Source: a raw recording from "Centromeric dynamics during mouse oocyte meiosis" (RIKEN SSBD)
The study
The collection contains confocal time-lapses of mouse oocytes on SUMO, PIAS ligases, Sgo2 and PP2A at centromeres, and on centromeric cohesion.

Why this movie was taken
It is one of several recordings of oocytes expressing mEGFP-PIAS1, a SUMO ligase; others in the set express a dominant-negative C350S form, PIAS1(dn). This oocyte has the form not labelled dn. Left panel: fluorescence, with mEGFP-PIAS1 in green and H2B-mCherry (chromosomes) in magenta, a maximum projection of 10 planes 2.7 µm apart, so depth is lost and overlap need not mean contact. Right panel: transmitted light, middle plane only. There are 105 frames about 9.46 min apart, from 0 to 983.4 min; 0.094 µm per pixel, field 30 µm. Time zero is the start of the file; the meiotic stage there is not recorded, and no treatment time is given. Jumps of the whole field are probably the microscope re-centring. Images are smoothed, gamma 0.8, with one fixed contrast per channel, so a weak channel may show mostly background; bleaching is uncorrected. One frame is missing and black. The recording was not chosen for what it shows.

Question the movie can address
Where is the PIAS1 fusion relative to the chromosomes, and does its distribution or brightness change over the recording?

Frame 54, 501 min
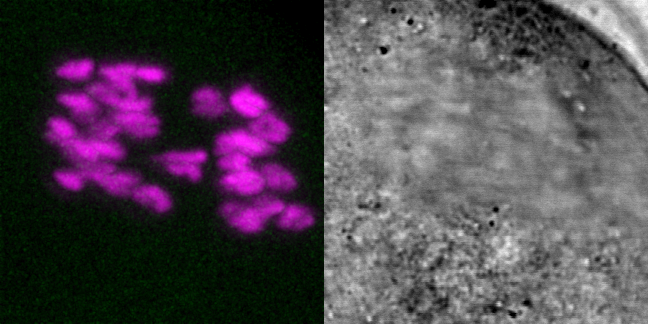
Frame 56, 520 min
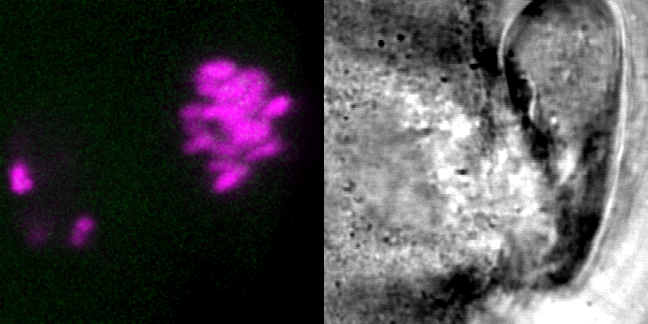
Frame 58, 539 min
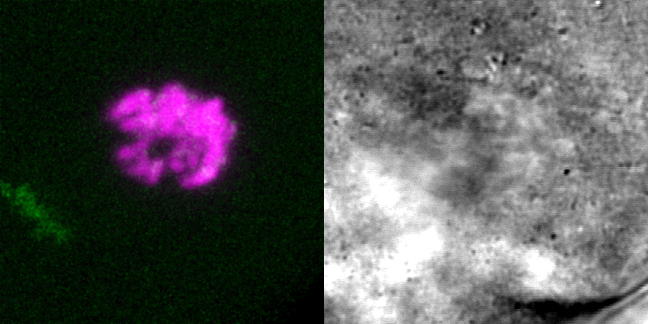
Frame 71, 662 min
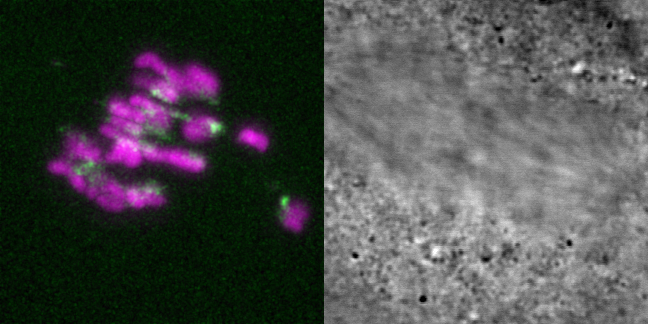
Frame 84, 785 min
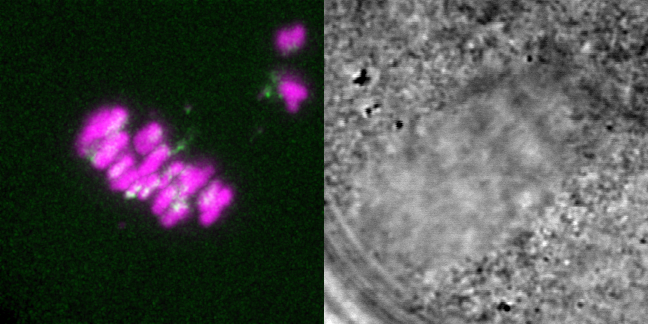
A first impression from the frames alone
A few large PIAS1 patches become strands linking dyads as the set is pulled apart. Seen: at 586 min mEGFP-PIAS1 forms discrete patches that look fewer than the 20 dyads expected, some beside rather than on H2B-mCherry. By 615 min the patches are chains and strands with little H2B-mCherry, including one running from the main group to an outlying dyad. By 643-671 min the strands are shorter and dimmer. Known: mouse pericentromeric satellites of different chromosomes can cluster, and unresolved DNA between chromosomes can form H2B-poor threads. Inference: PIAS1 may sit on shared pericentromeric material that joins several dyads after anaphase I. Spindle force would then draw it into tethers that break or are resolved. This treats the surge, strands and dyad scatter as one mechanical process, whereas the notes mention only stretching of each dyad. Alternatives are binding to microtubule bundles, or overlap in projection.

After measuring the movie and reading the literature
PIAS1 patches draw out into threads between chromosomes
After the first division of a mouse egg cell, bright patches of the protein PIAS1 on clumped chromosomes draw out into thin threads as the chromosomes spread apart; one long thread appears to link a stray chromosome to the main group, but in flattened images this cannot be proved.

Limits first. Whether threads join different chromosomes needs the original z-stacks and DNA and tubulin labels, none available here, and my population test for links gave no support.

After this oocyte's first division the PIAS1 fusion, barely visible on chromosomes before, gathers on the set that stays in view. Integrated green rises about fivefold in 57 minutes (frames 60-66) while the cytoplasm hardly brightens, so it is recruited locally. Patches lie at chromosome ends or beside them. Ten to sixteen maxima in a flattened clump cannot show that patches are shared.

As the set opens, patches become strands. Green off the chromosome mask climbs from 3% to 28% between frames 63 and 67 and falls to 6% by 71. The observation holds, with two amendments. Strand pieces are poor in H2B, not free of it: red exceeds distance-matched pixels in 17 of 18 frames, midzone bands show no comparable gain, and a beaded H2B thread is visible at frame 66. Short strands also persist or return at metaphase II.

Do strands join different dyads? At frame 67 a dim line spans 6.2 µm to an outlying dyad, at 18 units against at most 7.3 on parallel lines. It is the best case, one event in one oocyte, and its middle has no detectable H2B, which leaves microtubules open for that stretch. Of gaps of 3 µm or more, 3 of 9 gap-frames are positive. Strands touch two chromosomes no more often than a shifted copy, in 0 of 18 frames. Maximum projection of planes 2.7 µm apart could create apparent links by overlap; it would not create green lying off all chromosomes.

Patches recur in 3 of 3 other PIAS1 oocytes. Strands are clear by eye in L8 and L13, but only L8 has much off-chromosome green (19%; L13 7%, L4 6%). One ligase-dead oocyte, L28, scatters its dyads without patches; it is a single cell on its own contrast scale. L30 did not leave meiosis I in the frames viewed.

My reading: PIAS1 marks chromatin at chromosome ends, probably pericentromeric, and this is drawn into threads as dyads separate. Force, identity and tethering are inferred. Non-homologous satellite associations and chromatin bridges are known in mouse cells (PMC8699862), and PIAS action on cohesin at this transition is credited to Ding et al. 2018, probably the source, which I could not open. What remains new is the PIAS1-marked thread stage seen live.

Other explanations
1. Each dyad's own pericentromere is stretched, poleward or between sisters, and contacts to neighbours are projection (about 40%; may coexist). For: most strands sit on one chromosome end; bridging equals the shifted null; strands persist at metaphase II. Against: the 6.2 µm link at frame 67.
2. PIAS1 on microtubule bundles (about 20% for at least the long link). For: the fusion marks the H2B-free midzone at telophase, and the middle of the long link has no detectable H2B. Against: strand pieces carry H2B above bleed-through, begin at chromosome patches, and the spindle as a whole is not labelled.
3. Separated chromatids of one dyad, joined by their own centromeric DNA (about 10%): the two outlying objects at frames 66-70 could be partners; H2B size cannot settle it.
4. Bleed-through or display artefact as the cause of the strands (under 3%): no bleed-through from bright midzones; the pattern recurs in separate files. The single black frame, 39, is outside the interval.
5. Overexpressed PIAS1 alters the chromatin and does not only mark it: untestable here. The dn oocyte L28 has no marker that would show unlabelled threads.

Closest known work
Nearest opened: PMC8699862 (passages). Mouse spermatocytes show associations between satellite-rich pericentromeres of non-homologous chromosomes; it discusses stretched chromatin fibres and chromatin 'bridges' between chromosomes in interphase and metaphase spreads. Same kind of link; differs in sex, meiotic stage and fixed spreads, and PIAS1 is not in the passages read. What is left as new: PIAS1-marked threads, live, in early meiosis II of oocytes.
PMC12436617 (opened, passages): cites Ding 2018 for SUMO/PIAS at this transition; no strands in those passages.
PMC4207608 (abstract only): Drosophila oocyte heterochromatic threads needing topoisomerase II; achiasmate homologues in meiosis I.
PMC3338505 (abstract only): PICH, BLM and topoisomerase II at centromeric ultrafine bridges in mitosis; sister centromeres.
PMC12373852 (opened): my word search returned only methods text, so it tests nothing.
PMC8629431, PMC8013787 (opened): word searches gave no match; not read further.

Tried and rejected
- Bridging count against shifted green masks: 0 of 18 frames beyond the null (frame 66: 3 against 3.65; frame 67: 3 against 2.43; L8 frame 74: 4 against 2.62, p 0.13).
- Gap line test: 11 of 20 gap-frames negative, for example 3.3 µm at frame 67 (2.7 against a flank maximum of 5.0) and all four gaps at frame 68.
- H2B in the middle of the 6.2 µm link: none detected. Red excess on strands is near zero in two sibling frames: L13 frame 58 (2.3) and L4 frame 64 (-0.5).
- Bleed-through as the cause of red on strands: rejected.
- Rise in expression as the cause of the surge: rejected for frames 60-72.
- Orientation: L13 agrees within 20 degrees in 8 of 9 frames from 57 to 65 but not at 55-56; L8 and L4 have coherence of 0.15 or less and are uninformative.
- Breakage of a strand: not measured; 9.46 min sampling does not show it.
- Literature exclusion: incomplete; source not readable and all ten searches used.

